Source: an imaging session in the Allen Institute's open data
# A ready-made burst: how motor cortex won a single-neuron task without improving at it

One neuron in a mouse's motor cortex was given control of a water spout, and it won the first 46 trials in a row. It had little to learn. It was already firing large bursts while the mouse rested, some of them together with a group of other cells, and during the task that group fired more often. When the spout was made less than half as responsive, the bursts did not grow to compensate.

The more surprising activity lay around the burst. Two cells that were almost silent at rest came on as the spout approached, and stayed quiet during equally large bursts that could not move it. The sampled population fell quiet while the mouse drank, and part of it restarted just after the last lick. The rewarded neuron often went on firing, which held up the next trial. In total the mouse spent more time waiting for this neuron to stop than it spent using it to earn water.

## The circuit and the task

Layer 2/3 of motor cortex is a recurrent network whose excitatory neurons receive sensory and long-range input and feed the output neurons of layer 5. A brain–computer interface makes one of these cells, the conditioned neuron, solely responsible for reward. The circuit could respond by singling that cell out, or by calling up a larger pattern that happens to contain it. Using this task, Daie and colleagues (2026, bioRxiv preprint) found that mice improve within tens of trials and that the conditioned neuron increases its activity more than most surrounding cells. They deliberately chose neurons that were poorly tuned to the task at the outset. Here the chosen cell was effective from the start.

The mouse was a six-month-old female whose excitatory neurons made the slow calcium indicator GCaMP6s. Twenty hand-picked cells, 125 µm deep in primary motor cortex, were followed at about 19 frames per second through 4 minutes of rest and then 22.5 minutes of task. Activity is given as the percentage rise in fluorescence above a cell's baseline. The mouse's earlier training is not known.

On each trial the spout withdrew and a tone sounded. Whenever the conditioned neuron's fluorescence exceeded a threshold, about 25% above baseline, the spout stepped back towards the mouth, faster for brighter signals and with a delay of about 0.15 seconds. It had 10 seconds to travel 6 mm, and a lick then released the water. The mouse earned water on 102 of 106 trials.

A new trial could begin only after the neuron had stayed below threshold for half a second. The rig also scheduled 1 to 7 seconds of blue light between trials, starting 2.2 seconds after reward. The cells showed no clear response, and whether this light reached the brain is unknown.

## 1. One burst wins the trial

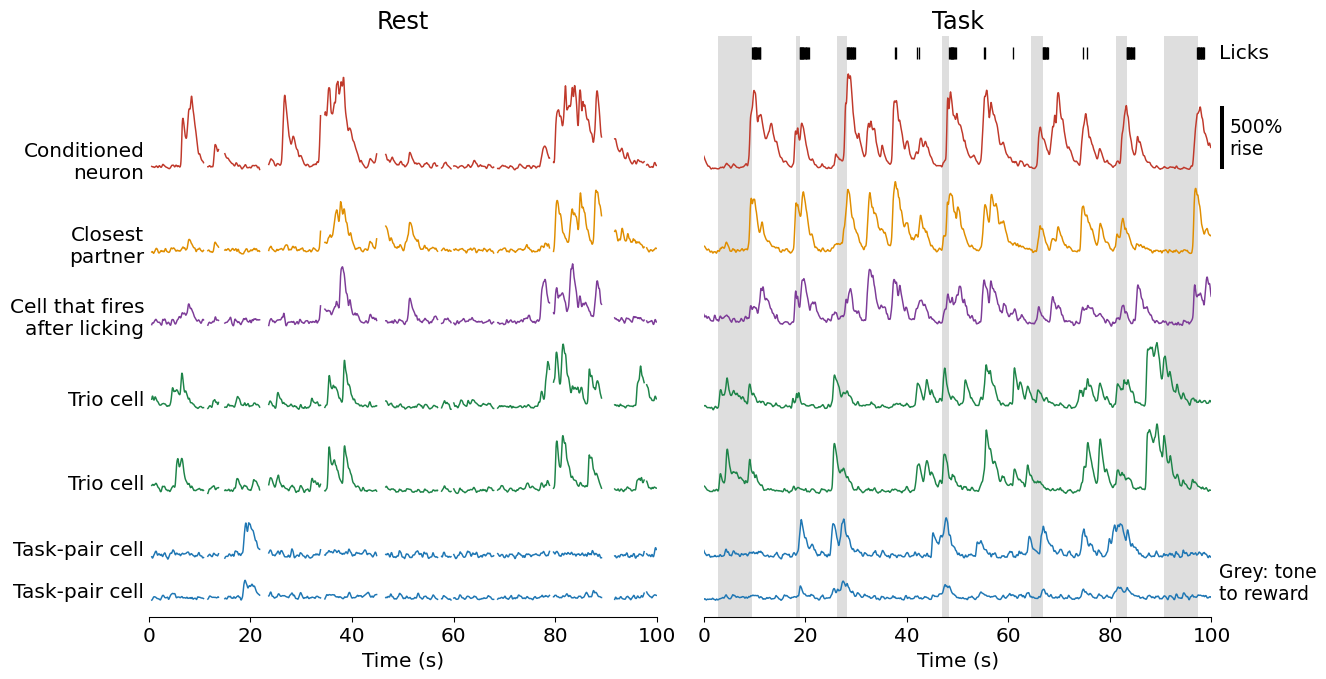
The traces show seven of the cells over 100 seconds of rest and 100 seconds of task. The conditioned neuron (red) works in abrupt bursts. The winning burst, the one that brought the spout home, rose in about a third of a second and peaked at a median of 470% above baseline. Water followed 0.8 seconds after its onset, and 83% of the spout's steps fell in the last second of travel. The first lick came a median of 0.7 seconds after burst onset, so licking the spout did not trigger the burst.

Trials differed mainly in when the burst came. The median delay from the tone was 1.3 seconds, but the central 80% of trials ran from 0.4 seconds before the tone to 4.4 seconds after it. During trials, bursts larger than 300% occurred about 14 times a minute, against 3 to 4 between trials and 3 at rest. Their likelihood stayed roughly level from half a second to six seconds after the tone. The trial therefore seems to put the circuit in a state where bursts are likely, without setting their exact moment.

The high success rate says little about timing skill. Replayed through the spout's rule at random offsets from the real trials, the neuron's task activity still won about 96% of them under the harder of the two settings used. It won 62% within three seconds, against 64% in the real task. Its resting activity would have won about half, and only 16% within three seconds. The task did make the neuron more active, and that alone was enough to win.

Counting every transient of at least 100%, the conditioned neuron produced 10 a minute in the task and 6 at rest. Its transients were the largest in the sample, with a median rise of about 350%. The median cell produced 4.5 a minute in the task, with a range of 0.3 to 10.6, and spent only a tenth of its time above 100%.

## 2. The burst belongs to a group that existed before the task

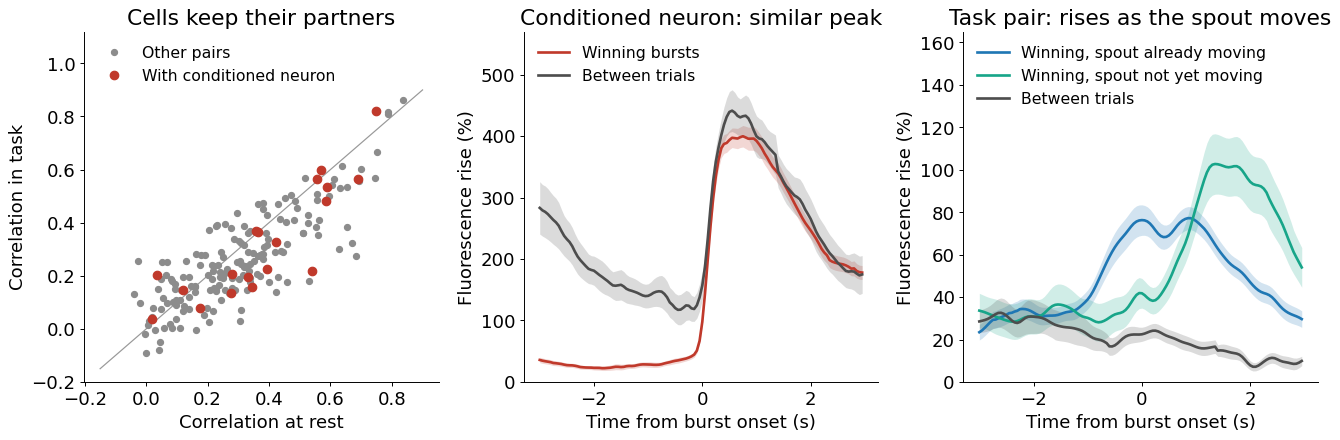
Cells that fired together at rest fired together in the task (left panel, one dot per pair). Across all 190 pairs, resting and task correlations agreed at r = 0.82, whereas shuffling cell identities never gave more than about 0.5. The conditioned neuron had one especially close partner, correlated with it at 0.74 at rest and 0.82 in the task, and four looser partners at 0.5 to 0.6. A separate trio of cells was tightly linked internally, at about 0.8 in both conditions, and only moderately linked to the conditioned neuron.

The closest partner had no influence on the spout, yet the task recruited it just as strongly. Its mean fluorescence rose 63% from rest to task, against 56% for the conditioned neuron and a median of 12% for the other cells. The two are unlikely to be one cell measured twice, because their frame-to-frame noise was nearly independent and each sometimes fired without the other.

At rest their link was intermittent. The partner strongly joined only 5 of the conditioned neuron's 11 bursts above 200%, all within two episodes of widespread activity, and without those episodes their correlation was 0.41. In the task it joined 94% of such bursts, starting with the first. The task thus made routine a pattern that was occasional at rest.

The relationships among the cells at rest were enough to predict 67% of the conditioned neuron's variance during the task from the other 19 cells. They predicted a rise of about 290% in the second before reward, and the measured rise was about 260%. Much of this rested on the closest partner, without which the explained variance fell to 36%.

An approaching reward could thus be read from very few cells. On held-out trials, the partner alone distinguished the final second before reward from earlier seconds of waiting with 95% accuracy, where chance is 50%. Among the remaining 18 cells, one chosen at random gave 71%, three gave 86% and eight gave 91%.

Nearly all 20 cells brightened before reward, but that overstates the size of the group. Even the quietest rose by 20 to 25%, enough to signal reward with 88% accuracy, and this could be light from surrounding axons and dendrites. Only seven cells exceeded 100% on most rewarded trials. The probable mechanism is shared input or recurrent excitation that was in place before the session. Reward delivered for one member would then reinforce whatever starts the whole group.

## 3. Two nearly silent cells come on as the spout approaches

Two cells, here called the task pair, produced a single shared transient in the whole rest period. In the task they produced about 5 and 2 a minute. The more active one fired 11 times a minute during trials and 3 to 4 times a minute between them. The two were correlated with each other at 0.67 but only weakly with the conditioned neuron, at 0.04 and 0.20.

The conditioned neuron offered a natural comparison, because it also fired 23 large bursts between trials with no licking and no possible reward. These rode on earlier activity but reached about the same level as winning bursts, near 400% (middle panel above). The task pair treated them very differently (right panel). It stood at about 70% during winning bursts and 20% during the others (p < 10⁻⁹).

Its timing went with the spout's. On 76 rewarded trials the spout had already taken a step or more before the winning burst, and the pair stood at 71% in the half second before burst onset. On the other 26, mostly bursts that began before the tone, it stood at 36%, not securely above the between-trial 21%, and climbed only once the burst had set the spout moving.

The pair is not sufficient to ignite the burst. In three of the four missed trials it averaged 61 to 111%, while the conditioned neuron averaged about 20% or less. In all three the spout had stalled a step or two short of the goal, close enough to lick. In the fourth miss it never came near, and the pair averaged only 25%.

What the pair encodes is open. It may sense the approaching spout, or carry the expectation of water or the preparation to lick. The two signals could also come from two parts of one neuron.

## 4. A harder task did not enlarge the burst

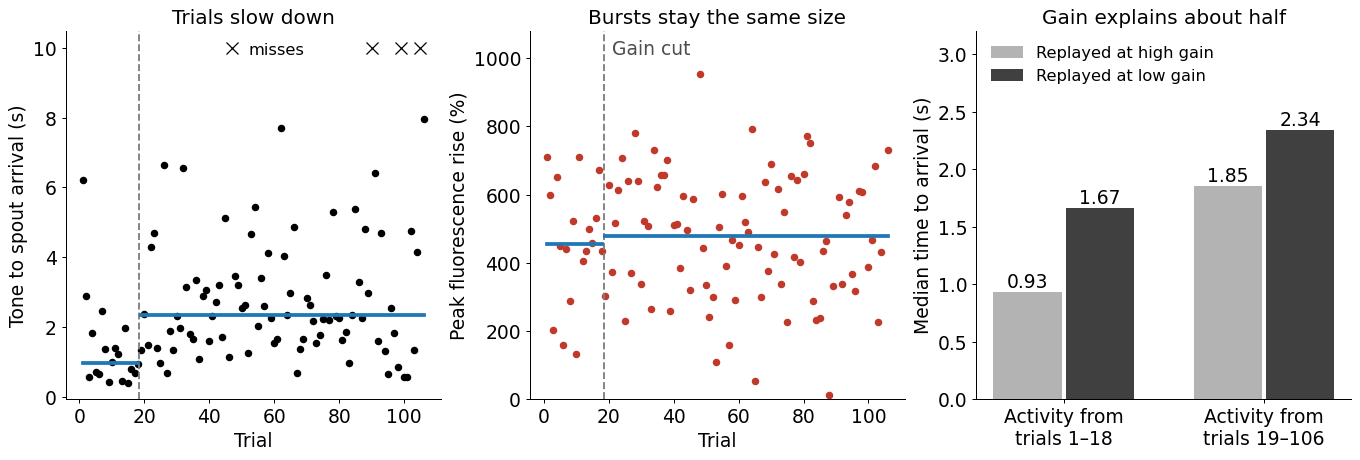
From about trial 19, the gain linking fluorescence to spout speed was cut to 43% of its former value. Until then, only the slow first two trials had hinted at learning. The median time from tone to spout arrival rose from 1.0 to 2.3 seconds and did not recover over the remaining 88 trials (left; blue lines are medians). All four misses came after the cut, three of them in the last 17 trials.

The winning burst stayed much the same (middle). Its median peak was 454% before the cut and 479% after. Activity in the second before reward changed by a factor of 1.13, with a 95% interval of 0.97 to 1.35. Restoring the old spout speed would have required roughly a doubling.

Replaying the recorded activity at either gain separates the machine's contribution from the brain's (right). The replay matches real arrival times to a median of 0.08 seconds. Early activity at the low gain would have taken 1.67 seconds instead of 0.93, so the gain explains about half of the slowdown, or a third if judged from the later activity. The remainder reflects later firing. Even at the original gain, the later trials would have taken 1.85 seconds (p = 0.005 against the early trials). Seven of the first 18 winning bursts were under way before the tone, compared with 10 of the following 84.

There was one hint of refinement. Two of the looser partners became less active before reward as the session went on (rank correlations with trial number of −0.42 and −0.47), while the conditioned neuron held steady. The group may have been shedding members, although slow drift of the focal plane could look similar.

The likeliest reason for so little adaptation is that little was at stake. The existing burst still won 95% of trials, and the cut itself cost a typical trial only 0.3 seconds, partly because large bursts had exceeded the level needed for top speed. Declining thirst could explain the later firing. With one gain change at one point in the session, its effects cannot be separated from those of passing time.

## 5. The network falls quiet during drinking and restarts after the last lick

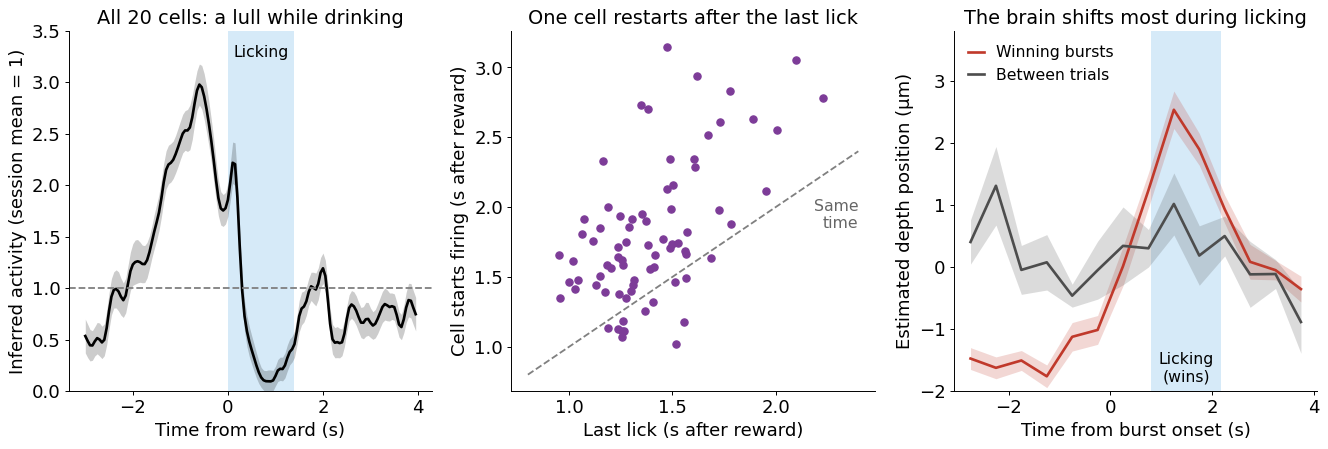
Each reward drew a bout of about 12 licks lasting 1.4 seconds. Firing ran on through the first few licks, and then fluorescence in most cells decayed with little sign of new activity (left). From half a second into the bout, activity inferred by allowing for the indicator's slow decay was about a sixth of its session average, and every one of the 20 cells was below its own average. Randomly shifted reward times never gave less than 63%. The exact depth is uncertain: assuming a faster indicator decay leaves about half of average activity, still only a quarter of the level just before reward.

Most cells recovered as licking ended, and five rebounded significantly above their average. The clearest, one of the conditioned neuron's looser partners, restarted on 76 of 102 rewarded trials, a median of 0.4 seconds after the last lick and usually before the blue light was due. Its timing followed the mouse's behaviour (middle). For each extra second of licking it fired 1.1 ± 0.2 seconds later (r = 0.57). The conditioned neuron restarted on 42 trials, a median of 0.55 seconds after the last lick, and tracked the bout's length in the same way.

The lull might be simple recovery after a burst, since the dip after bursts without licking was not reliably shallower. The restart is the stronger evidence for a link to drinking, because a fixed recovery period would not stretch with the licking.

A plausible guess is that these cells are concerned with limb or postural movements that stop while the mouse drinks and resume when it finishes. Inhibition recruited by licking, followed by release, would give the same pattern.

## 6. In total, stopping the neuron took longer than starting it

The conditioned neuron was above threshold for 74% of the task, compared with 34% of the rest period, partly because its baseline was brighter. The next trial could not begin until it fell below. Beyond the programmed pauses between trials, the mouse waited a total of 351 seconds for this to happen. All the trials together, from tone to reward or time-out, took 306 seconds.

The typical wait was short, at 1.1 seconds against 2.3 for a trial, and the long ones came with repeated firing. After 42 rewards with no further transient, the median wait was 0.05 seconds. The 15 longest waits, up to 23 seconds, each involved two to six fresh transients and together made up 60% of the lost time. The restart after licking did not by itself reliably lengthen the wait (2.3 against 0.6 seconds, p = 0.1). Larger winning bursts were followed by longer waits (rank correlation 0.44), as expected from an indicator that takes seconds to fade.

The rules thus pulled the neuron in two directions, since a larger burst shortens one trial but delays the next. Daie and colleagues likewise saw the intervals between trials lengthen as conditioned neurons grew more active.

## 7. The winning burst may accompany a body movement

Limb movements were not measured here, but the brain's position was estimated about once a second. Winning bursts were followed by a median shift of about 3.8 µm in depth (right panel above) and under 2 µm sideways. The depth shift had the same direction on 93% of rewarded trials. It peaked during licking, but about 1.6 µm of it was present before the first lick. Depth tracked the conditioned neuron more closely than it tracked any other cell, at r = 0.68 in the task and 0.65 at rest.

Locomotion and licking are known to displace the brain, and displacement in depth can distort fluorescence (Ryan and colleagues, 2020, Journal of Physiology). Such distortion is unlikely to have produced these bursts. They were more than fivefold increases in brightness with the slow decay of a calcium signal. Equally large bursts between trials came with a shift of only 0.7 µm. The conditioned neuron and its partner also remained correlated at 0.68 after allowing for motion.

Licking probably explains much of the shift. The early part may reflect a stereotyped movement, with the conditioned neuron among the cells active during it. This remains a guess. The position estimate comes from the same images as the activity and could be biased when many cells brighten at once.

## What this session adds

In this mouse, control through a single neuron rested on a group of cells that already fired together at times. The task raised how often that group fired, brought in a separate pair of cells that came on with the spout's approach, and left the size of the burst alone. Twenty selected cells cannot show how common such groups are, or whether earlier training built this one. They do show that near-perfect performance can arise with no measurable strengthening of the rewarded cell over a session. Whether cortex singles out one neuron may depend on whether its existing patterns fail to earn the water, and here they rarely failed.

